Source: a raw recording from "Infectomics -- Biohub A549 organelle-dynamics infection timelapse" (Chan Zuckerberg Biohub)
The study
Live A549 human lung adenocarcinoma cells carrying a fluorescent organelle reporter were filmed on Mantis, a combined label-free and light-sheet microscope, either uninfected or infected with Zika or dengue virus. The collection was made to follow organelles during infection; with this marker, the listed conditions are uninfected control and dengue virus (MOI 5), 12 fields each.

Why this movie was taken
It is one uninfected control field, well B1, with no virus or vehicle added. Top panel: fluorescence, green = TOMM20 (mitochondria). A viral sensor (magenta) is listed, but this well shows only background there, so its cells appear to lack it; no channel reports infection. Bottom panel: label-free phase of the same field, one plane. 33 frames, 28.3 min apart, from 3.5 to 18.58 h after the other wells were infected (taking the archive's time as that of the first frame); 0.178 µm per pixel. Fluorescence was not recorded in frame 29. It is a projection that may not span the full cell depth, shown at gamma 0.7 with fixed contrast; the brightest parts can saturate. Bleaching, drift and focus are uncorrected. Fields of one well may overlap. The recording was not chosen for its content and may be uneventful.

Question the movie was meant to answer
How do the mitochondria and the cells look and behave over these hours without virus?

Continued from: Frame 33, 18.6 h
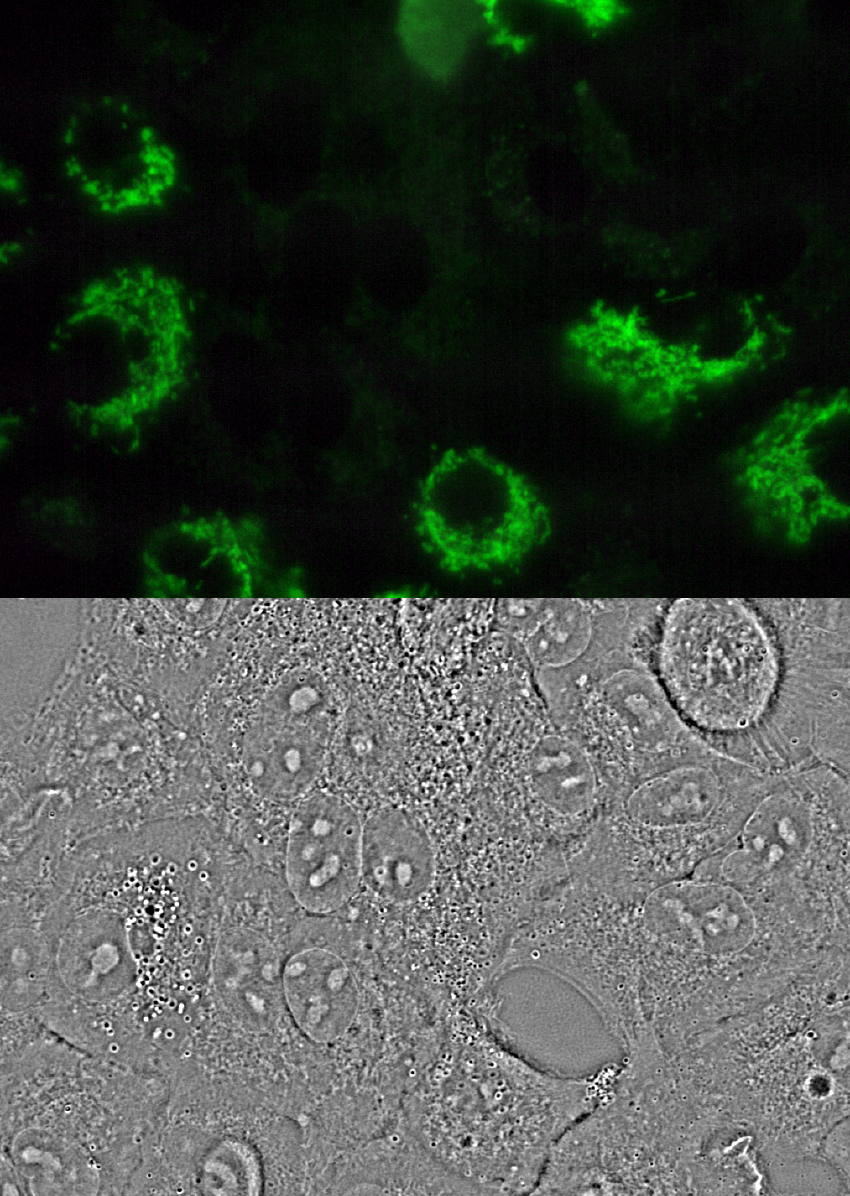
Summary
These A549 cells move by alternating actin-driven spreading with actomyosin contraction, they divide repeatedly, and mitochondria travel and reshape with each cell body. At 3.5 h they form patches separated by open gaps. From 4.0 to 5.9 h cells bridge the upper gap. From 7 to 15 h, cells along its edges repeatedly contract and re-spread, and the spindle cell withdraws and re-contacts its neighbour until a lamella broadens the contact at about 15.3 h. By 16.2 h a small rounded hole remains, about half that area at 18.6 h, while much of the lower-right space is covered.

Mitochondria stay mostly perinuclear, passing between crescents, rings and packed discs. The gap-edge cell shows this best: a packed disc when contracted (10.6 h) and an open ring once flat (18.6 h).

Three cells very probably divide: at the lower left (8.7 to 9.2 h), at the upper right (chromosome sets apart at 15.3 h) and mid-left (15.8 to 16.2 h). A fourth rounds up in mitosis at 18.6 h, and a left-edge cell may have divided at about 10.6 to 11.5 h. Daughters of the upper-right and mid-left divisions keep labelled mitochondria. No cell is seen dying, but a rough body at the upper edge, unchanged throughout and with diffuse signal, is probably a cell dead from the start.

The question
The movie answers it partly. For cell behaviour it is clear: without virus, cells stay attached, migrate, close open space (3.5, 10.6, 16.7 and 18.6 h) and pass through mitosis within about an hour of rounding (8.7 to 9.6 h; 15.8 to 16.7 h). For mitochondria, bright cells show perinuclear networks with short tubules and some long ones (right-edge cell, 10.6 and 12.5 h), and no sustained, general fragmentation.

Fusion, fission and mass cannot be judged: sampling is every 28.3 min, perinuclear crowding hides tubules, focus varies (5.4 h), and many cells are too dim. TOMM20 was missing at 12.0 and 16.7 h. One field with few bright cells is a limited baseline, and infection effects need the dengue wells. Rounding, blebbing and brief contraction occur here in normal division, so they are not by themselves signs of infection.

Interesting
1. A small round body stays beside the clustered nuclei of the central cell or cells from 3.5 to 18.6 h, appearing as two adjacent bodies at about 11.5 to 14.3 h. It could be a micronucleus in a multinucleate cell, perhaps after failed cytokinesis. Confidence is low to moderate, since cell borders there are unclear. DNA, lamin and membrane labels would test both ideas.

2. The granule-rich cell's tight cluster loosens, and mitochondria gather on the same side of the nucleus by 17 to 18.6 h. Redistribution is fairly certain; contact is not, because this is projection overlap. Lipid-droplet and LAMP1 or lamellar-body labels, imaged in 3D, would identify the granules; nocodazole would test microtubule dependence.

3. The hole becomes rounded and smooth-rimmed, then shrinks from roughly 650 µm² at 16.2 h to somewhat over 300 µm² at 18.1 to 18.6 h, with ruffles from 17.6 h. Rim tension and lamellipodia may act together. Confidence is moderate for the shape and closure, low for the mechanism. Live actin and myosin imaging, laser cuts of the rim, and Arp2/3 or myosin II inhibition would separate them.

